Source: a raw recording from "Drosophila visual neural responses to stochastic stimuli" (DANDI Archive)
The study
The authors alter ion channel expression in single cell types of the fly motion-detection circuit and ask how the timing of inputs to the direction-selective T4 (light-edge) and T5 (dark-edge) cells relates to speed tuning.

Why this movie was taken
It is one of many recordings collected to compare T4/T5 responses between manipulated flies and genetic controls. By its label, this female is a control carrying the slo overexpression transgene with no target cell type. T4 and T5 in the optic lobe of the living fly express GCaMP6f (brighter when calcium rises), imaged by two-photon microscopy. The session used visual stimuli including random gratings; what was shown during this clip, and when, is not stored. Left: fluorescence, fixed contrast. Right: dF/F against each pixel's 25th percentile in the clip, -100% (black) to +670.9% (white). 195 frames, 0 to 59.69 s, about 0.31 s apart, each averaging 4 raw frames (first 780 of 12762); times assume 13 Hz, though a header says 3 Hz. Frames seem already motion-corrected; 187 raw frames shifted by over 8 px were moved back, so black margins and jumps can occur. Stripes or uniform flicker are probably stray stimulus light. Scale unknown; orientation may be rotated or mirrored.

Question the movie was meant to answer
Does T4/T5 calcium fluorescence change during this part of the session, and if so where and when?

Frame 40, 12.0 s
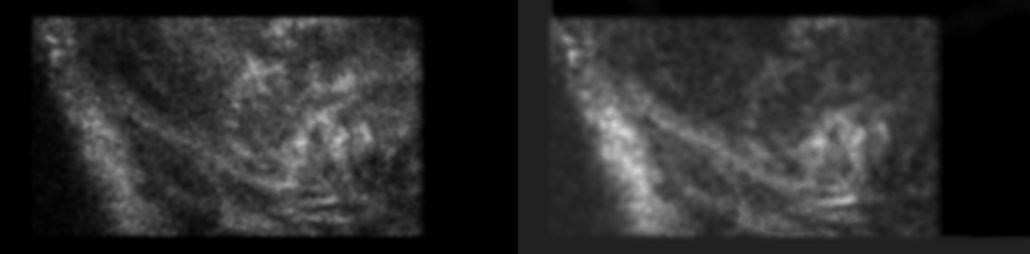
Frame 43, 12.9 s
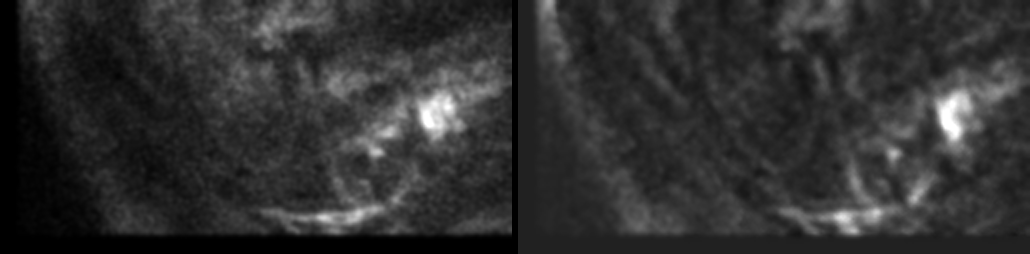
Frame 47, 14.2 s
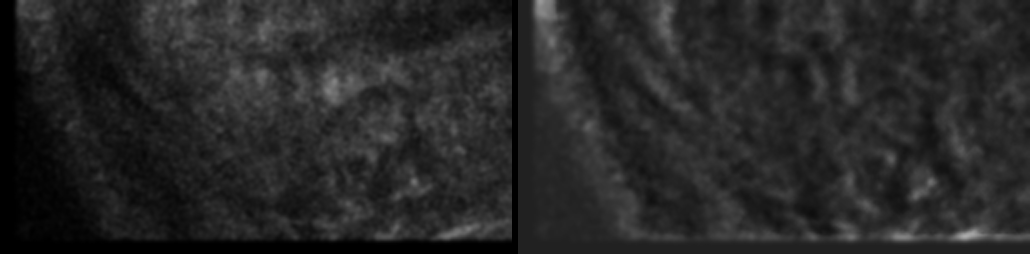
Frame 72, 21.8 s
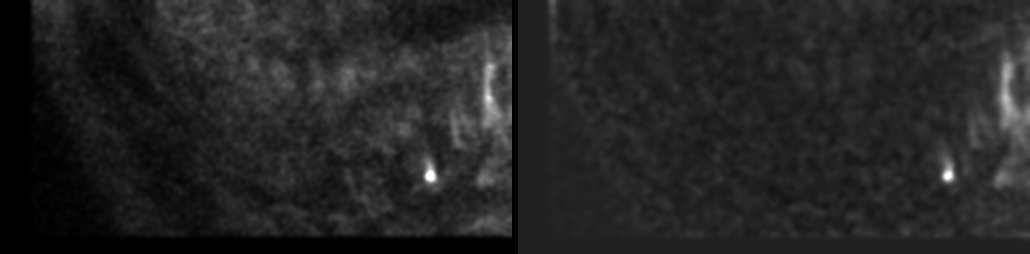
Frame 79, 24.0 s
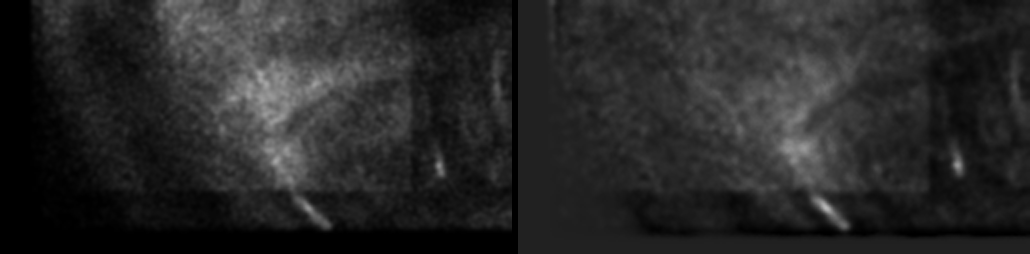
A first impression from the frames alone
Four bouts look like a direction-by-second-factor (perhaps contrast) design read out by different T4/T5 compartments. Seen: bouts 1 and 2 sweep outward and are strongest in the patch beside the profiles. Bouts 3 and 4 sweep inward and are strongest in the extension. Independently, the outer band flares in bouts 1 and 3 but hardly in 2 and 4. Known: T4 and T5 tuned to the same direction share a lobula plate layer, while their dendrites lie in different neuropils. Inference: patch and extension could be terminal layers for opposite directions, used by both T4 and T5. The band could hold the dendrites of only one of the two types, and bouts would alternate edge polarity. A small patch of tissue would then separate direction and contrast without separate labels. There is only one complete example of each combination.

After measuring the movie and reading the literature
Fly motion cells separate direction from a second factor
In six flies out of six, filmed over the same minute of what looks like one fixed light show, activity swept one way in the first two bursts and the opposite way in the next two, in largely different places, while an outer band lit up strongly only in bursts one and three; textbook light-edge and dark-edge motion cells would do this, but what the flies were shown is not recorded.

T4 and T5 cells are the fly's first direction-selective motion detectors. T4 gathers input in the innermost medulla and answers light edges; T5 gathers input in the lobula and answers dark edges. Both end in the lobula plate, where each layer holds one preferred direction. A view with the medulla band and two lobula plate layers should report direction by layer, and polarity by whether the band joins in.

First, what could not be tested: there is no stimulus log, no T4-only or T5-only label, and only the first minute. Contrast polarity is therefore an inference.

The pattern itself is real. In the main movie bouts 1 and 2 run rightward into the patch (1.81, 2.64 there; 0.39, 0.50 in the extension), and bouts 3 and 4 run back along the extension (2.30, 2.18; patch 0.65, 0.84). The band rises 1.90 and 3.08 in bouts 1 and 3 but 0.27 and 0.09 in bouts 2 and 4, with the neuropil as active in all four. It survives without registration and with display gamma undone.

Five other flies show bouts at the same times (mean r 0.65; largest null 0.28). Over six flies the sweep is rightward in 12 of 12 bouts 1-2 and leftward in 12 of 12 bouts 3-4. The band is strong in 12 of 12 odd bouts (1.30-3.08) and weak in 12 of 12 even ones (at most 0.43). Response maps group by direction in 12 of 12 same-direction pairs against 24 of 24 others. Two adjacent layers are clear in five of six; the sixth movie has a split frame.

Some measurements go the other way. The band is not silent in even bouts in one control (0.42, 0.43). It rises between bouts in another (frames 88-100) and stays raised after bout 1 in others. Even bouts are weaker in the neuropil in 9 of 12 pairs, so a strength difference is part of the picture; the main movie, where even bouts are the stronger, is the chief evidence that strength alone does not explain the band. All flies seem to share one stimulus order, so six flies do not separate polarity from another alternating factor.

The best reading remains moving edges in two directions and two polarities, about 85% likely, with T4 dendrites in the band. That is known organisation, seen here again in six flies, and not a discovery. The source paper could not be opened. A lead, weak even bouts in 2 of 2 CT1 cac-RNAi flies, rests on too few flies, and the matched control lies close to them.

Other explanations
(1) Parity is another alternating stimulus factor (speed, bar versus edge, contrast strength): about 10%. For: no log, and all six flies seem to share one order, so six flies do not break the confound; even bouts are weaker than their odd partners in the neuropil box in 9 of 12 pairs. Against: in the main movie both even bouts exceed their odd partners while its band changes only 0.27 and 0.09.
(2) Adaptation or strong/weak alternation alone: about 4%. For: the same 9 of 12 weaker pairs. Against: band recovers in bout 3 in 6 of 6; the main movie shows no neuropil loss.
(3) Motion, focus, registration or averaging: about 1% as the main cause. For: many shifted and seamed frames, often in bouts. Against: 6 of 6 movies, with and without my registration, including rec_15983024 with 10 moved raw frames; local travelling activity.
(4) Stray stimulus light: under 1%. Against: activity follows cell processes, and band and neuropil dissociate.
(5) Names swapped (band = lobula, odd bouts = dark edges): about 8%; a variant within direction x polarity. Against: outer position and long crossing fibres look like medulla layer 10 (by eye).

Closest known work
Nearest opened: PMC7069908 (passages; review of Maisak et al. 2013). Same: a different direction in each lobula plate layer, identical maps for T4-only and T5-only lines, T4 answering ON edges and T5 OFF edges, T4 from medulla layer 10 and T5 from lobula. Different: here mixed label, no log, band and terminal zones in one view. What is left as new: nothing in principle, only a six-fly replication.
PMC5582866 (opened, passages): T4 dendrites in proximal medulla, T5 in lobula; layers 1/2 front-to-back/back-to-front; single-column stimulation.
PMC8769539 (opened, passages): GCaMP6f in T4/T5 terminals, ON and OFF edges, regions sorted by contrast and direction; terminals, not the medulla band.
PMC5047565 (opened, passages): gratings activate distinct lobula plate sublayers; no polarity split in the passages read.
PMC6797552 and PMC8371135: search abstracts only.

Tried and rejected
First registration run failed on a library argument, rerun. Registration, display gamma and chance timing were rejected as causes. Could the product have made it? The clip averages 4 raw frames, is a fixed-contrast excerpt (first 780 of 12762) from one plane: averaging makes seams and blurs sweeps but cannot give the same parity and reversal in six flies; the excerpt does limit us to one example per combination.
Measurements against or inconclusive: slow band rise in rec_15982247 outside bouts (0.79) and, in rec_15983355 and rec_15983100-series check movie rec_15983225, sustained band elevation after bout 1 (up to 0.44 and 1.05). In rec_15983024 spontaneous-looking patches light between bouts (frames 58-70). Very high outside-bout band values in rec_15983328 (about 7) come from the band entering and leaving the frame, so it is the weakest case. Layers not resolved there. Frames 28-35 match frames 187-193 at r 0.90 in the main movie but 0.65, 0.49, 0.28, 0.01, -0.04 elsewhere, so a repeated stimulus is not shown. Fifth bout absent in rec_15983355. Even-bout band slopes carry almost no signal.

